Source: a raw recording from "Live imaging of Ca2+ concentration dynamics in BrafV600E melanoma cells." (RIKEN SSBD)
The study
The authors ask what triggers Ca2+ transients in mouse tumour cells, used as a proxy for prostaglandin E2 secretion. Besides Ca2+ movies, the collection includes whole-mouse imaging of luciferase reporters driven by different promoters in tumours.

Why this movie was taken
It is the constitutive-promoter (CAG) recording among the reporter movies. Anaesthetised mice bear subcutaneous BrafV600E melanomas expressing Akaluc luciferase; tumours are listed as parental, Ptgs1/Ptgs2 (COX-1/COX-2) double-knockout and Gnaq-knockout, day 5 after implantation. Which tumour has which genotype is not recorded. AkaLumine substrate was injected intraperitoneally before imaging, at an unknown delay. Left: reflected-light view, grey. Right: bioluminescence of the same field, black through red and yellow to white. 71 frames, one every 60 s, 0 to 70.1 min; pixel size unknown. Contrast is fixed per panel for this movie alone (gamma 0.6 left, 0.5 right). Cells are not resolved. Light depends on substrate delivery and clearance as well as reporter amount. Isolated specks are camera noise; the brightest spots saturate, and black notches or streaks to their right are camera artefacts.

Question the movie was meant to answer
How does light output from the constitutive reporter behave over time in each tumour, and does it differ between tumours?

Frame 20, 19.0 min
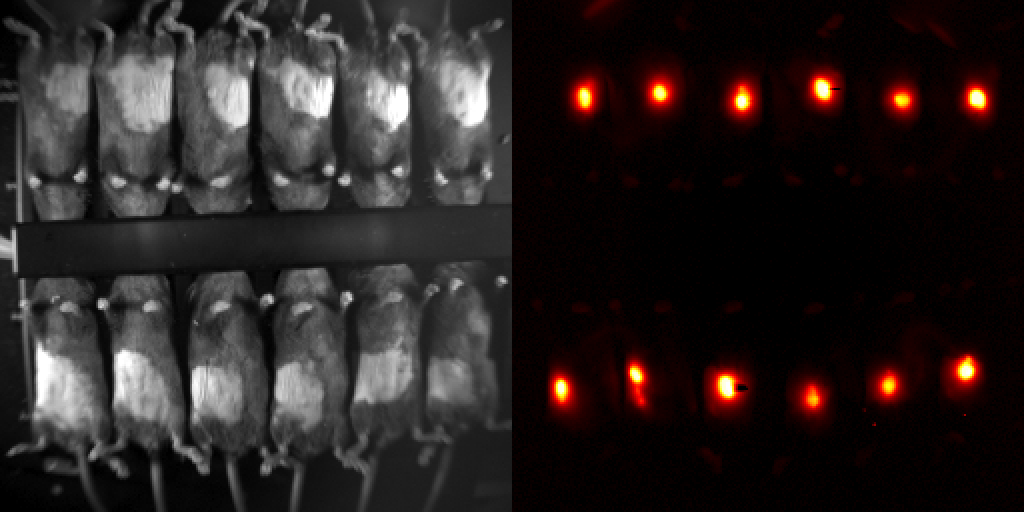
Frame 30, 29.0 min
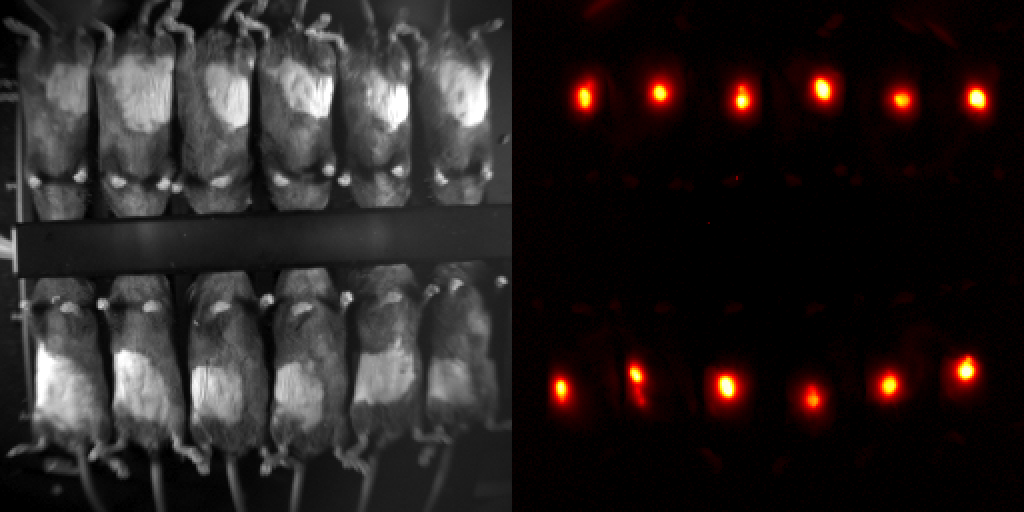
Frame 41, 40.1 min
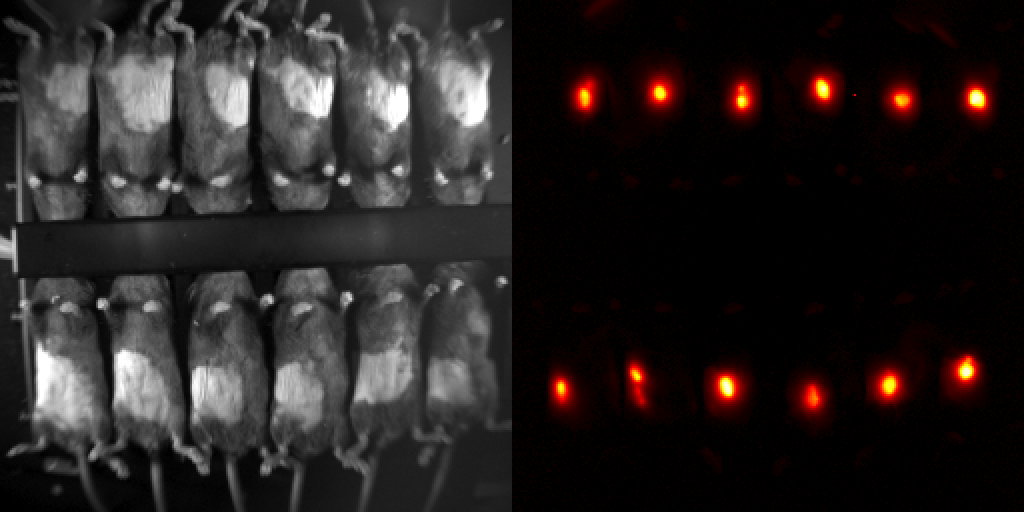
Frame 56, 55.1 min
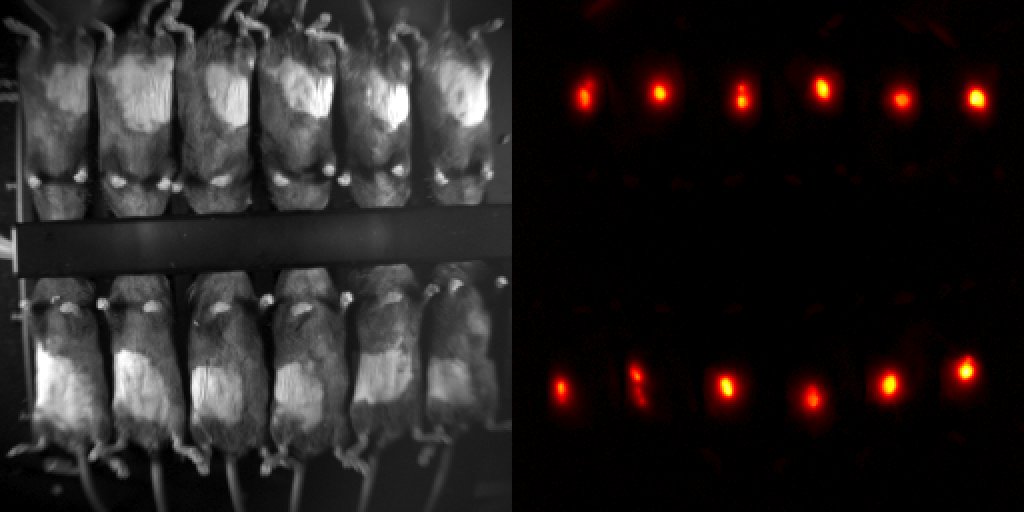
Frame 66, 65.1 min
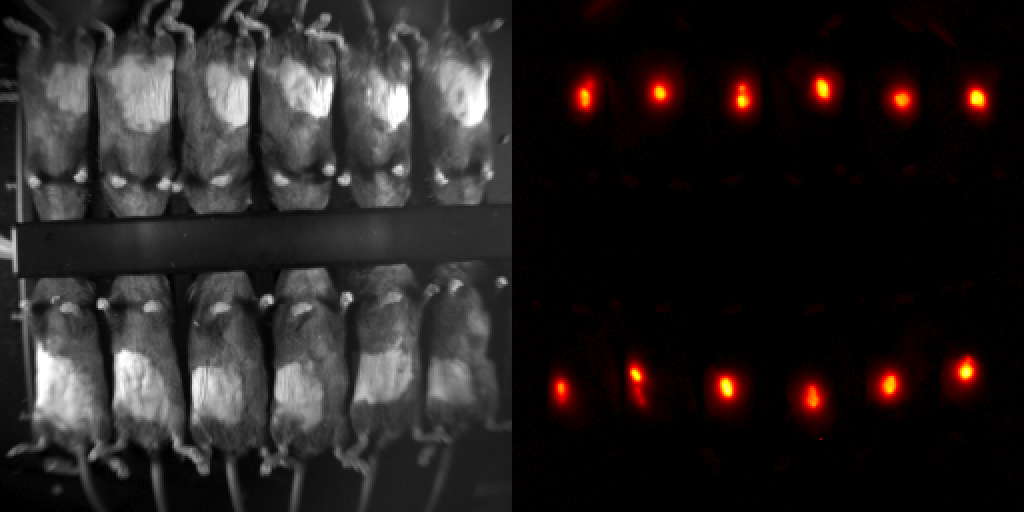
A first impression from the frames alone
The grafts that faded most mostly rebrighten most, so part of the fade may be reversible suppression rather than substrate loss. The frames show the divided graft and the upper row's first and third mice losing light strongly between 19 and 55 min, then regaining over 40% or nearly doubling by 65 min. The slow faders (both sixth mice and the lower row's fifth) do not recover. Recovery within minutes requires that Akaluc and usable AkaLumine were still available. The earlier notes read the fade mainly as washout. A reversible limit on oxygen, ATP or blood flow under anaesthesia, or on light escape through the tissue, would fit this pairing better for those grafts. The lower row's first mouse is an exception: it faded strongly but regained little, so it may have truly lost substrate. The link to perfusion or oxygen is inference.

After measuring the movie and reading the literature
Six of twelve fading tumours rebrighten together
After about 40 minutes of fading, 6 of 12 mouse tumours brightened again within the same few minutes, shortly before the mice visibly moved, so some lost light was recoverable; waking is a plausible but untested cause.

The cause of this rebound is untested: the record gives no anaesthetic, flow, oxygen or dosing data, and the only other movie ends at 24.5 min. It is one event in one movie.

What is seen is solid. Twelve grafts were integrated in linear light. In 6 of 12, every value at frames 64-66 exceeds every value at frames 58-61. Three rise strongly: the divided graft L2 1.87-fold, U3 and U1 1.4-fold. Both sixth mice keep falling. Against extrapolated decay, all nine smooth grafts leave the range of 24 placebo windows, though U6 and L6 only by a few per cent. Onset is shared, near 60 min, not 55 min.

The reader's pairing is weaker. Loss and rebound correlate over twelve grafts (rho 0.76), but not within the seven strong faders (rho 0.21), and in the nine smooth grafts the result depends on the windows chosen (p from 0.005 to 0.10). The data show two groups rather than a graded rule. L1, which faded most, barely recovers.

A synchronous turn followed by movement at frames 67-71 suggests that anaesthesia lightened. Earlier evidence of arousal is poor: small pose changes at frames 61-65 are no larger than earlier in the movie for most mice, and a nominally static region changed as well. Camera effects are excluded by the grafts that keep falling. In-plane movement is too small in the responders, and skin reflectance over the grafts changes by at most 1.4%, but tilt or depth is not excluded.

Inside L2, loss and rebound covary: the bright upper part lost 82% and rises 2.2-fold, the lower part lost about 57-60% and rises about 1.15-fold. That favours local supply or local light escape over uniform enzyme relief. It is one graft; U3, also two-lobed, is nearly uniform.

So "part of the fade is reversible" is supported for six grafts. "Rather than substrate loss" is not: returning flow could bring substrate as well as oxygen, and starved grafts would gain most. By frame 66 at most about a quarter of the lost light had returned (24%, L2), so washout remains a reasonable account of most of the fade.

The kind of event is known. Increasing tumour blood flow during a declining curve raised xenograft light at once (PMC3723249), and anaesthetics lower bioluminescence mainly through haemodynamics (PMC3254645). What remains is a spontaneous, unequal Akaluc rebound, which I did not find in print; the probable source paper could not be opened.

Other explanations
1. Redelivered substrate, the fade being ordinary washout. About as likely as oxygen within the best explanation. The reader's step "recovery means substrate was still available in the graft" does not follow: blood or peritoneum could resupply it, and starved grafts would gain most. Against: L1.

2. Skin, fur or trunk shift altering light escape, about 25% as main cause, higher for L2 at the flank edge. For: pose changes begin in frames 62-66; L2's spatial gradient. Against: trunk shift for U1, U3 and L2 is 0.15 px or less to frame 66; light centroid moves about 0.4 px or less in these grafts; pose change does not track rebound (rho 0.25, p 0.43); skin reflectance over grafts changes 1.4% or less. Those reflectance changes are not all null: U1-U3 and L4 fall 0.6-1.4%, at or above the 0.4% placebo spread, though far smaller than the light change. Tilt or depth change is not excluded.

3. Relief of direct anaesthetic inhibition of luciferase, about 15%. Volatile agents halve firefly luciferase activity, reversibly (PMC3254645). Against: rises differ from none to 1.87-fold and across L2. For: 9 of 9 smooth grafts deflect upward at least slightly, and inhibition may bite harder at low substrate. Agent and Akaluc sensitivity unknown.

4. Camera gain, saturation or display, under 3%.

5. Genotype: not testable; labels missing.

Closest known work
NEAREST: PMC3723249 (opened). Subcutaneous luciferase xenografts; nicotinamide at 30 min of a declining curve raised light at once in all tumours; tourniquet release restored it in 2 min; hypoxia abolished it. Same: a fade interrupted by a rapid rise when supply improves. Differs: firefly luciferase with D-luciferin and a deliberate intervention. Left as new, if real: a spontaneous synchronous rebound with Akaluc late in a session, unequal between grafts and, in one graft, between lobes.

- PMC3254645 (opened): isoflurane mice emit 40% of the light of awake mice, mainly for haemodynamic reasons. Differs: compares conditions, not a rebound within one recording.
- PMC8803776 (opened): intraperitoneal AkaLumine gives an early Akaluc peak and a rapid fall, supporting washout for the fade; 30 min only.
- PMC3566035 (opened in part): flux depends on anaesthesia; no late rise in passages read.
- PMC2910476 (abstract only): time to peak changes with tumour age.

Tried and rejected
- Camera gain or saturation: U6 and L6 keep falling; near-saturated pixels vanish by about frame 30. Lamp level in the reflected-light view varies several per cent, without matching the rise.
- Projection, averaging or excerpting: every frame was used, with no projection; 8-bit, gamma-inverted values cannot create the rise, since core, outer ring and peak pixels agree. Display clipping at black and earlier saturation bias the size of the loss, not the rise.
- In-plane displacement to frame 66: too small in the main responders.
- Graded loss-recovery relation: not established. Decay rate instead of loss: rho 0.48, p 0.19 in nine smooth grafts.
- Lobe difference as a general rule: 1 of 12.
- Early pose change as proof of arousal: not distinctive.
- Frames 67-71: not used, because mice move.
- First motion and lobe script failed on NaN, rerun.

